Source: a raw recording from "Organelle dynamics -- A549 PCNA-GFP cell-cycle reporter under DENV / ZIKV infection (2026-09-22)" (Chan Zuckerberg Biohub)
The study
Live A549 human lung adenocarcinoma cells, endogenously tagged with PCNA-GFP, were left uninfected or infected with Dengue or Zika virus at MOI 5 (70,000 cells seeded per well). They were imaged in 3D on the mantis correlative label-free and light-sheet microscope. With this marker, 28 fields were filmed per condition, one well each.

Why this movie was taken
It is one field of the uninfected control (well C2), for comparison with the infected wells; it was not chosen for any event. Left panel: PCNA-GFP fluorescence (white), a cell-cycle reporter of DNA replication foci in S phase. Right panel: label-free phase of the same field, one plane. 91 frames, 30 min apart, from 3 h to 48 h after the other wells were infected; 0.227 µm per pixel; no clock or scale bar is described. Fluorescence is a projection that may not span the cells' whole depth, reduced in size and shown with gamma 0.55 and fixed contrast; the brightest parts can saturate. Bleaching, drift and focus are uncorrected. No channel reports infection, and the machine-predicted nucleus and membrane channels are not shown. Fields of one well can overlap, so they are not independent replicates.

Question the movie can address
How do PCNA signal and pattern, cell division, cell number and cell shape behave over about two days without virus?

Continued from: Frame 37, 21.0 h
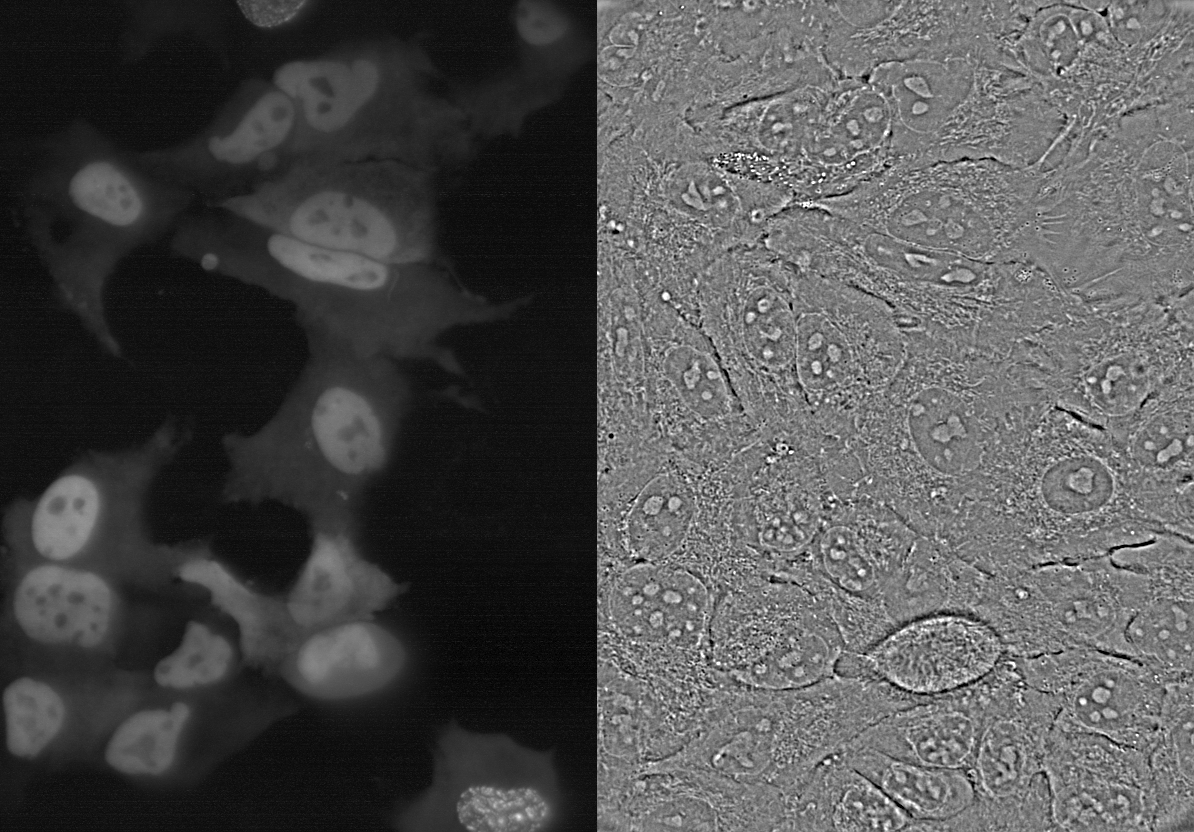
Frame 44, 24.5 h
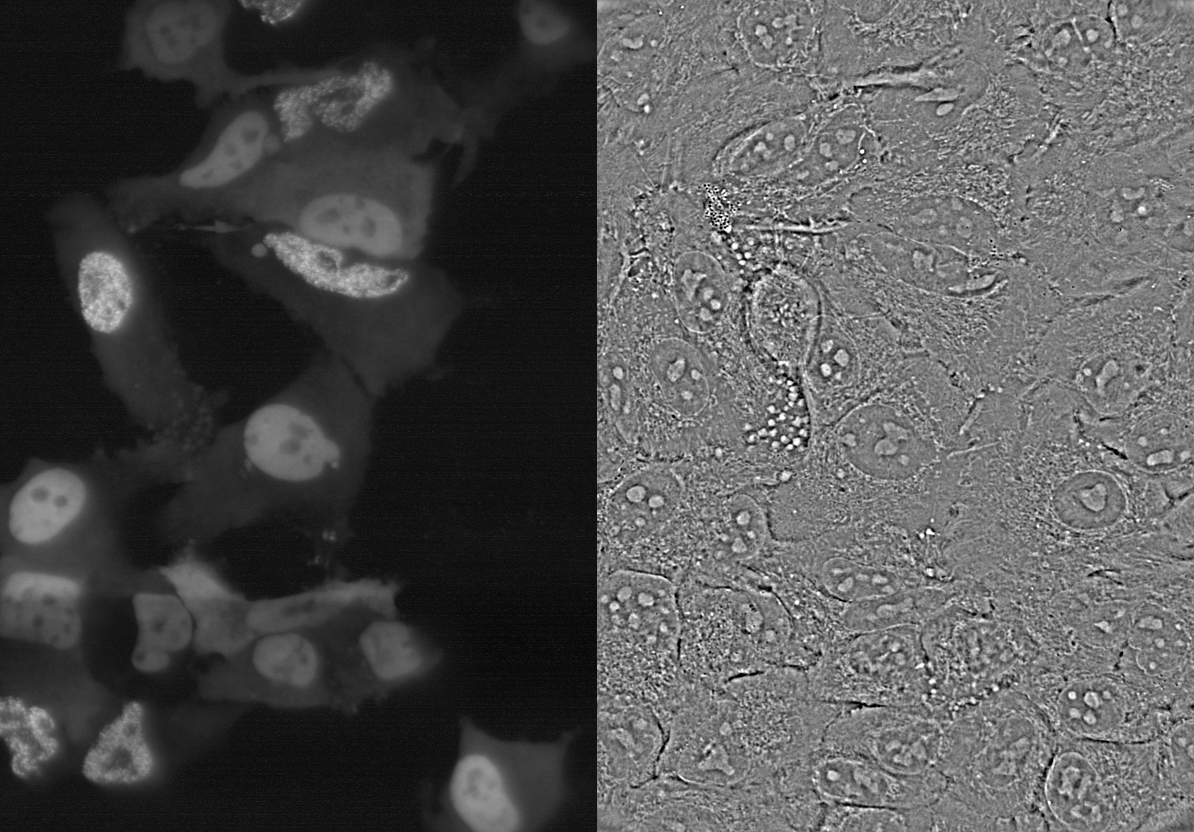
A wave of S-phase entry now runs through the labelled cells. Five previously smooth nuclei load PCNA onto DNA: the upper-left nucleus and the narrow one of the central upper pair by 22.0 h, two lower-left nuclei by 23.0 h, and one at the top by 23.5 h. The first two are the sisters born at 15.0 h, now far apart, so both left G1 after about 7 h, within one frame of each other. Shared inheritance, such as the cyclin and inhibitor levels their mother left them, could align them. The two lower-left nuclei are not sisters: one was born at 11.0 h and spent 12 h in G1, while its own sister remains smooth; the other comes from the cell in mitosis at 16.5 h and took about 6 h. The foci become denser over the next hours as more replication sites fire.

The lower-edge nucleus loses its coarse foci between 22.5 and 23.0 h, ending about 16 h of granular PCNA, which supports the earlier S-phase reading. The smaller lower-pair cell is fully rounded at 21.5 h and two daughters by 22.0 h; they flatten and re-import PCNA, reaching early G1.

A central low-PCNA cell rounds up abruptly by 24.5 h, leaving beaded remnants. This could be mitosis or early death.

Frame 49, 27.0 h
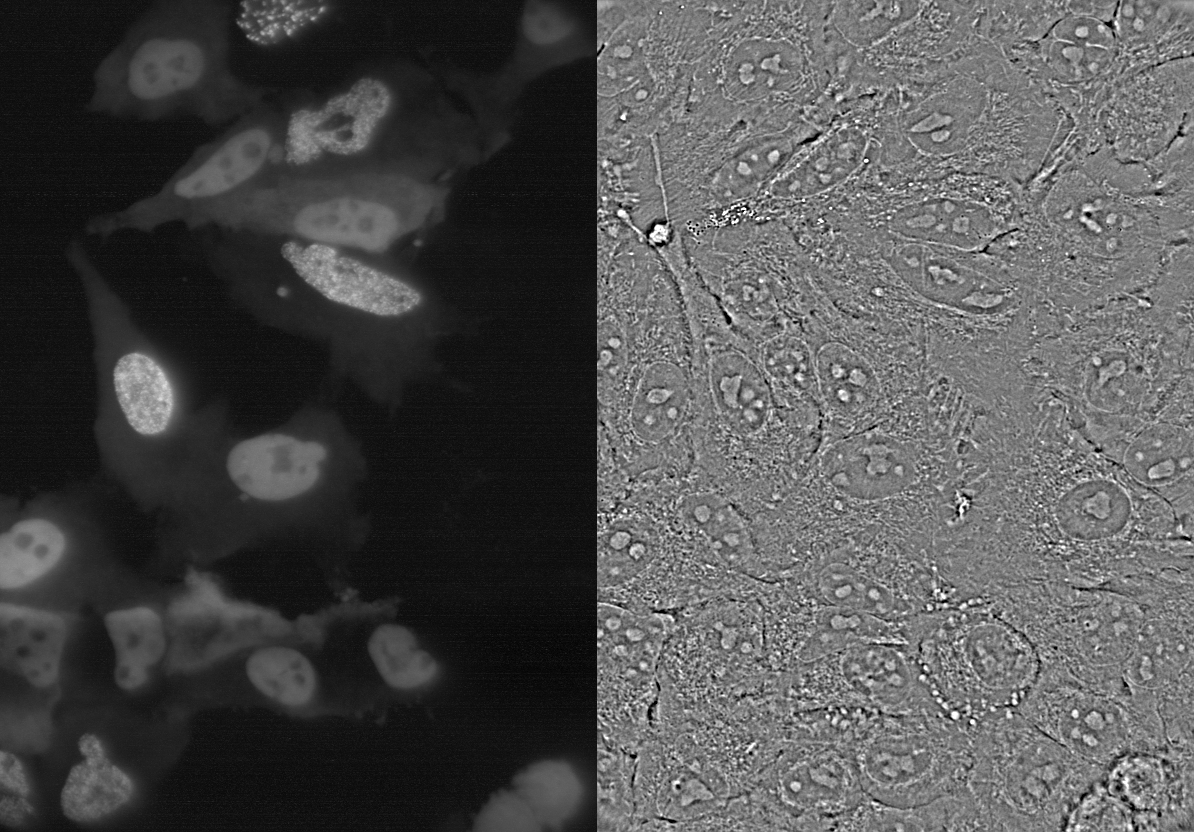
The cell I left open between mitosis and early death was dividing: the low-PCNA central cell becomes two rounded daughters at 25.0 h. They flatten by 25.5 h and regain nucleoli by 26.0 h, so nuclear structure and rRNA transcription resume within about an hour.

At the lower edge, a labelled cell also divides. It is the one that left S phase by 23.0 h: its nucleus is smooth through 26.0 h, PCNA is diffuse in a fully rounded cell at 26.5 h, and two daughters touch at 27.0 h. Its G2 lasted about 3.5 h, somewhat longer than the 2 to 2.5 h of three earlier cells.

The S-phase wave continues, with none of the recent entrants clearly finishing. The upper-left nucleus keeps dense, fine foci while its cell crawls down toward the central cell, drawing out a thin tail, so replication does not halt migration. The top nucleus shows discrete, bright foci, suggesting later S.

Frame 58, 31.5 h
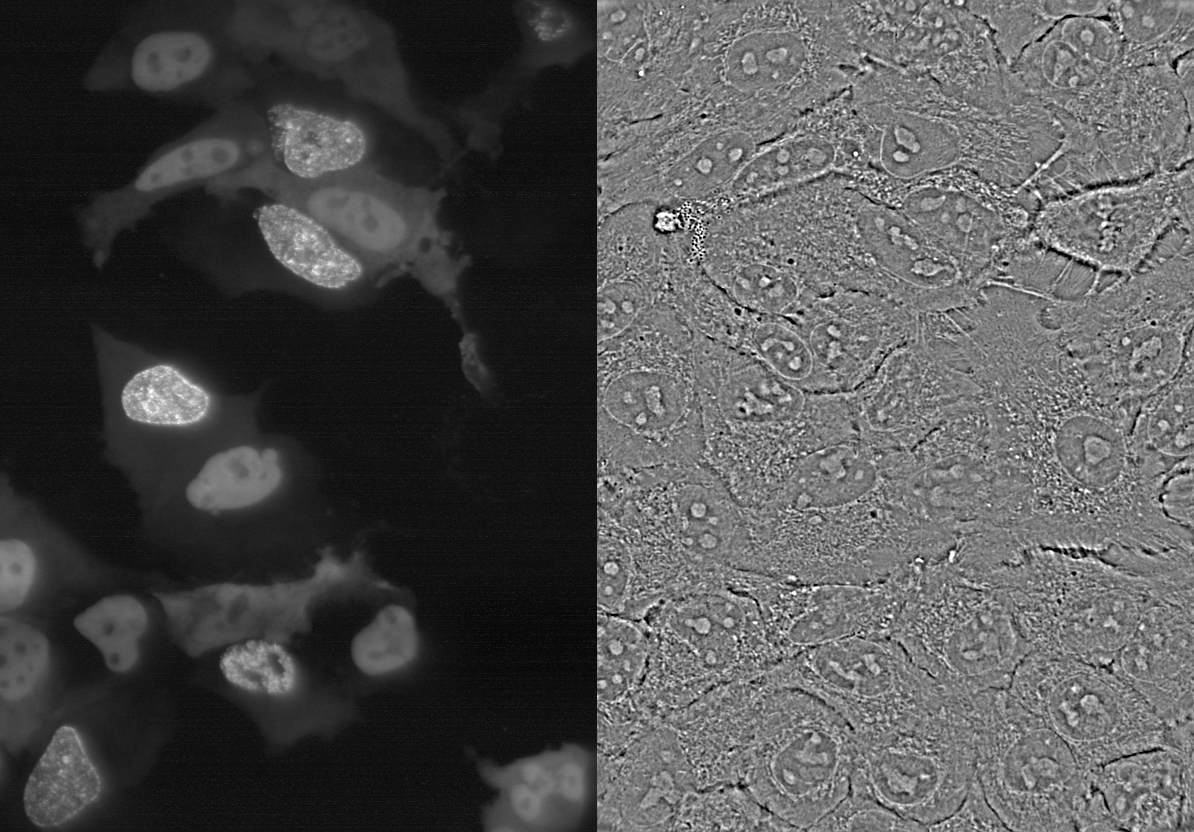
The top nucleus, which I judged to be in later S phase, finishes replicating and divides. It has exchanged discrete foci for smooth PCNA by 28.0 h. By 30.0 h the cell has rounded with dilute PCNA and no clear nucleus, and by 30.5 to 31.0 h two cells occupy the site and flatten. G2 again takes about two hours.

Other nuclei are still replicating. In the bright left nucleus, fine foci have given way to larger ones and a sharp rim by 31.0 h, suggesting mid-S, about nine hours after entry. A lower nucleus gains foci at 30.0 h and patchier clumps around its nucleoli within another hour. It is a daughter of the 22.0 h division, so its G1 lasted about 8 h; its sister is still smooth.

Two low-PCNA cells pass through mitosis without labelled PCNA. A central cell contracts around its condensed chromosomes at 28.5 h, flattens by 29.0 h and by 30.0 h is two cells with nucleoli. Another at the right shows a metaphase plate and retraction fibres at 31.5 h. The lower-edge daughters flatten and regain nucleoli.

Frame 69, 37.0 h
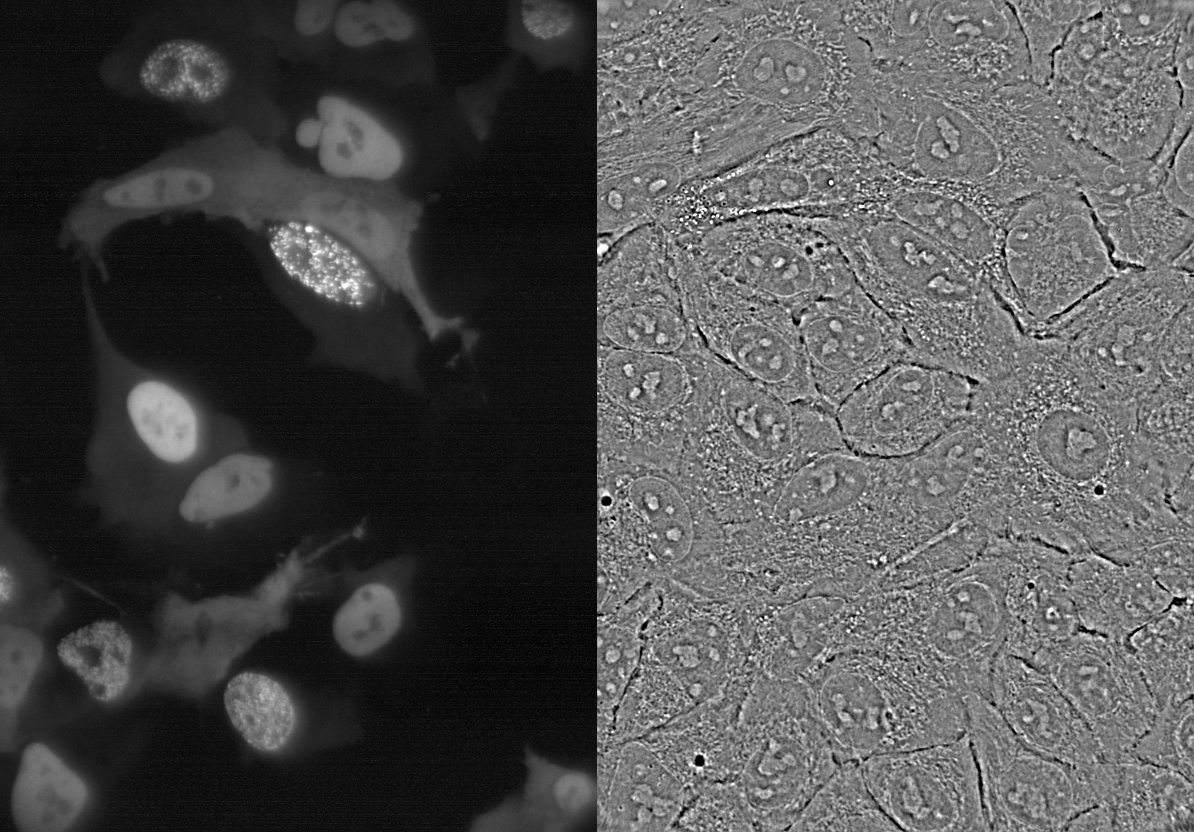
The S-phase wave that began at 22 to 23 h now breaks nearly together. Three nuclei, the bright left one, the irregular upper one and the lower-left corner one, still carry coarse late-S foci at 36.0 h but hold smooth PCNA by 37.0 h, so the last clamps have unloaded. In the left nucleus, mid-S foci enlarge from 33.5 h, then reduce to a few very bright clusters, probably late-copied heterochromatin. Its S phase lasted about 14.5 h. Its sister, the narrow upper nucleus, entered with it but remains in late S, so their synchrony is loosening.

Others replace them. The lobed lower-left nucleus gains foci by 35.0 h, twelve hours after its sister in the corner, which shows how widely G1 can vary between sisters. A left-edge nucleus starts at 36.0 h, after staying smooth since 3 h, and the upper-left one by 37.0 h. The nucleus that entered at 30.0 h changes from clumps to finer, more even foci, probably as more sites fire.

The low-PCNA metaphase cell has split into two by 32.0 h. Two more low-PCNA cells at the lower right round up at 32.5 and 33.5 h, the first clearly dividing at 33.0 h.

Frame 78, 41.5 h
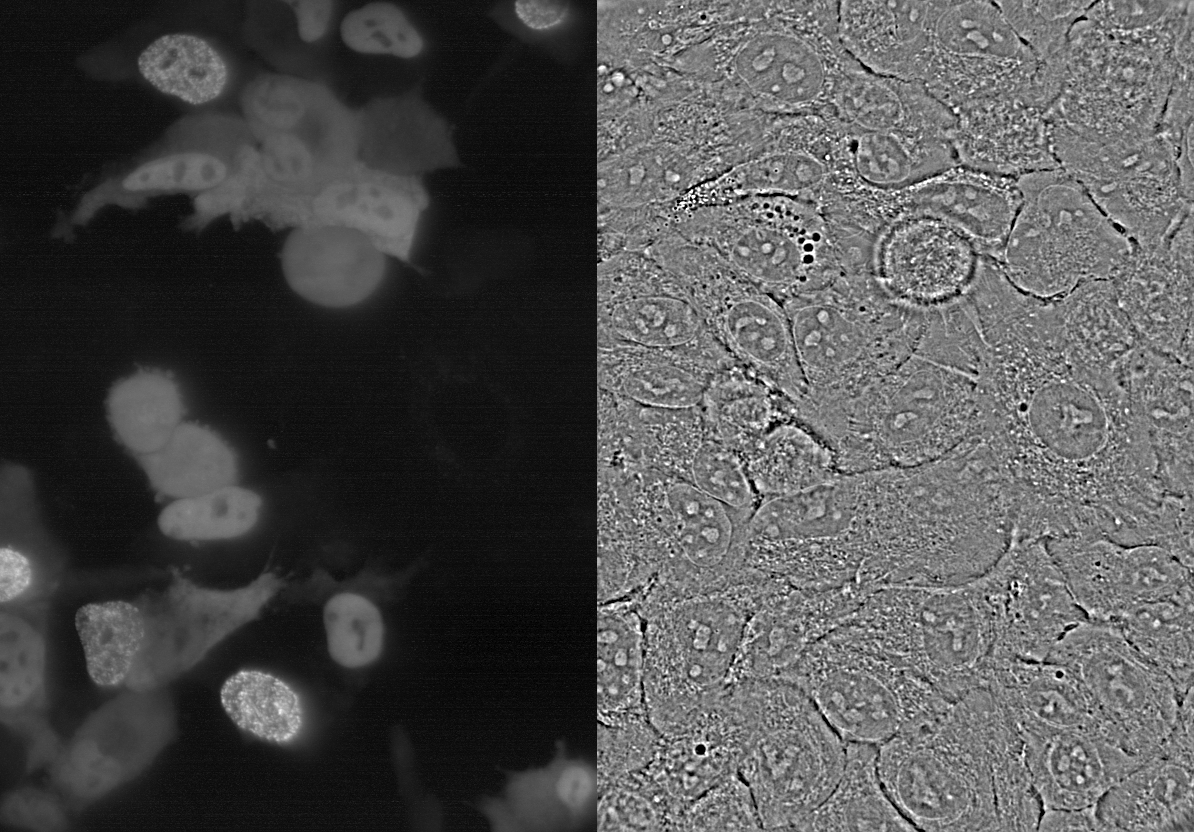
The cohort that entered S phase together is now dividing together, at 40 to 41.5 h. The bright left cell keeps smooth nuclear PCNA through 40.0 h, has lost its nuclear boundary at 40.5 h, is a sphere of even PCNA at 41.0 h, and is two abutting, blebbed daughters at 41.5 h. Its G2 of roughly 4 h is longer than the usual 2 to 2.5 h. Born at 15.0 h, it completed a full cycle in about 26.5 h. The lower-left corner cell is two rounded daughters at 40.5 h, 29.5 h after its own birth.

The irregular upper cell is round at 40.0 h and split at 40.5 h. By 41.5 h two dim nuclei re-form close together on one side, while the flat, dimmer cell on the other shows no PCNA-bright nucleus; chromosomes may have been shared unequally, though a nucleus could be hidden.

The narrow upper nucleus thins to a few very bright foci at 38.0 h and unloads by 38.5 h, ending about 16.5 h of replication. Its cell rounds up at 41.5 h, a G2 of about 3 h. The upper-left nucleus fills with finer foci, while the 30 h entrant becomes brighter and more sharply speckled, probably mid-S.

From about 38 to 39 h low-index vesicles, probably vacuoles, accumulate in a low-PCNA cell.

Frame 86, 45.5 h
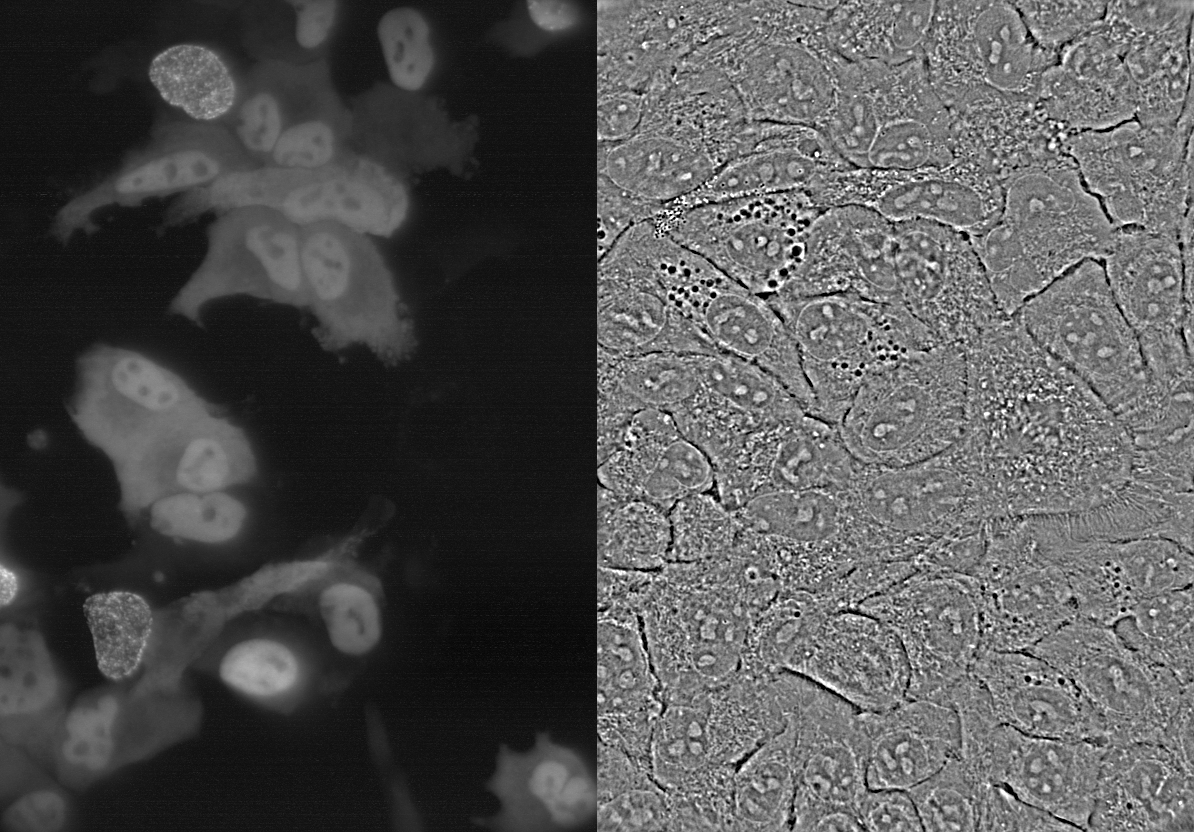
The cell that entered S phase at about 30 h now finishes replicating. Its foci coarsen into a few very bright clusters from 42.0 to 43.5 h, then PCNA is smooth by 44.0 h. This S phase of about 14 h matches the earlier cohort, and the cell is still in G2 at 45.5 h. The upper-left and lobed lower-left nuclei keep fine foci and a sharper rim, suggesting progress toward mid-S.

The rounded narrow-nucleus cell has divided by 42.0 h, completing a cycle of about 27 h since its birth at 15.0 h. Its daughters and the left cell's daughters flatten and regain nucleoli, yet at 4 h after division their nuclei hold only about 1.4 times the cytoplasmic PCNA, against about three times in the daughters born at 15 h. Their nuclei are not dimmer than those; the cytoplasm is brighter, so a larger total pool or thicker cells could account for it as well as slow import. The left pair's shared border fades, probably through overlap, though incomplete separation is possible.

Low-PCNA cells still divide, including one at the lower right. A large right-hand cell loses its nuclear outline by 45.0 h, possibly entering mitosis. Low-index vacuoles now fill several neighbouring cells, so vacuolation alone would not indicate infection.

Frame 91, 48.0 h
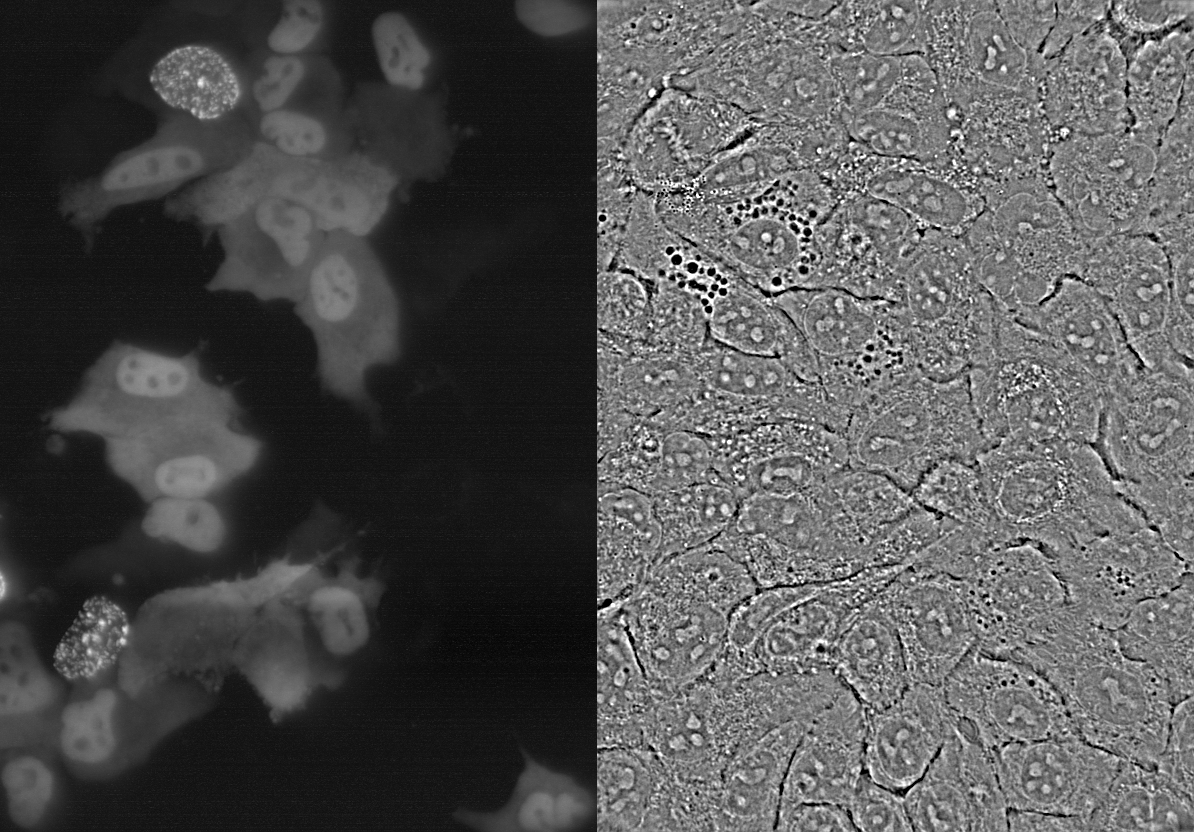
The G2 cell completes its cycle. Having unloaded PCNA by 44.0 h, it is a sphere of dilute PCNA at 46.0 h, two rounded daughters at 46.5 h, and flattening by 47.0 h. Born at 22.0 h, it took about 8 h of G1, 14 h of S phase and 2 h of G2, a cycle of 24.5 h. Its sister has kept smooth PCNA for the full 26 h, so close kin can cycle or stay out of S phase in the same surroundings. The new daughters' nuclei barely stand out at 48.0 h, though the bright spread cell beside them blurs the comparison.

The cell at the upper right edge has lost its bright foci by 46.0 h and rounds up with dimmer PCNA at 48.0 h, again after about two hours. The upper-left and lobed lower-left nuclei gather fewer, larger foci, progressing from mid toward late S.

The large right-hand cell was indeed in mitosis, becoming two cells with retraction fibres at 46.0 h. A central low-PCNA cell yields blebbing daughters at 47.5 h, and another shows a metaphase plate at 48.0 h. Many uninfected cells therefore still cycle in a nearly closed sheet, so contact inhibition is at most partial.

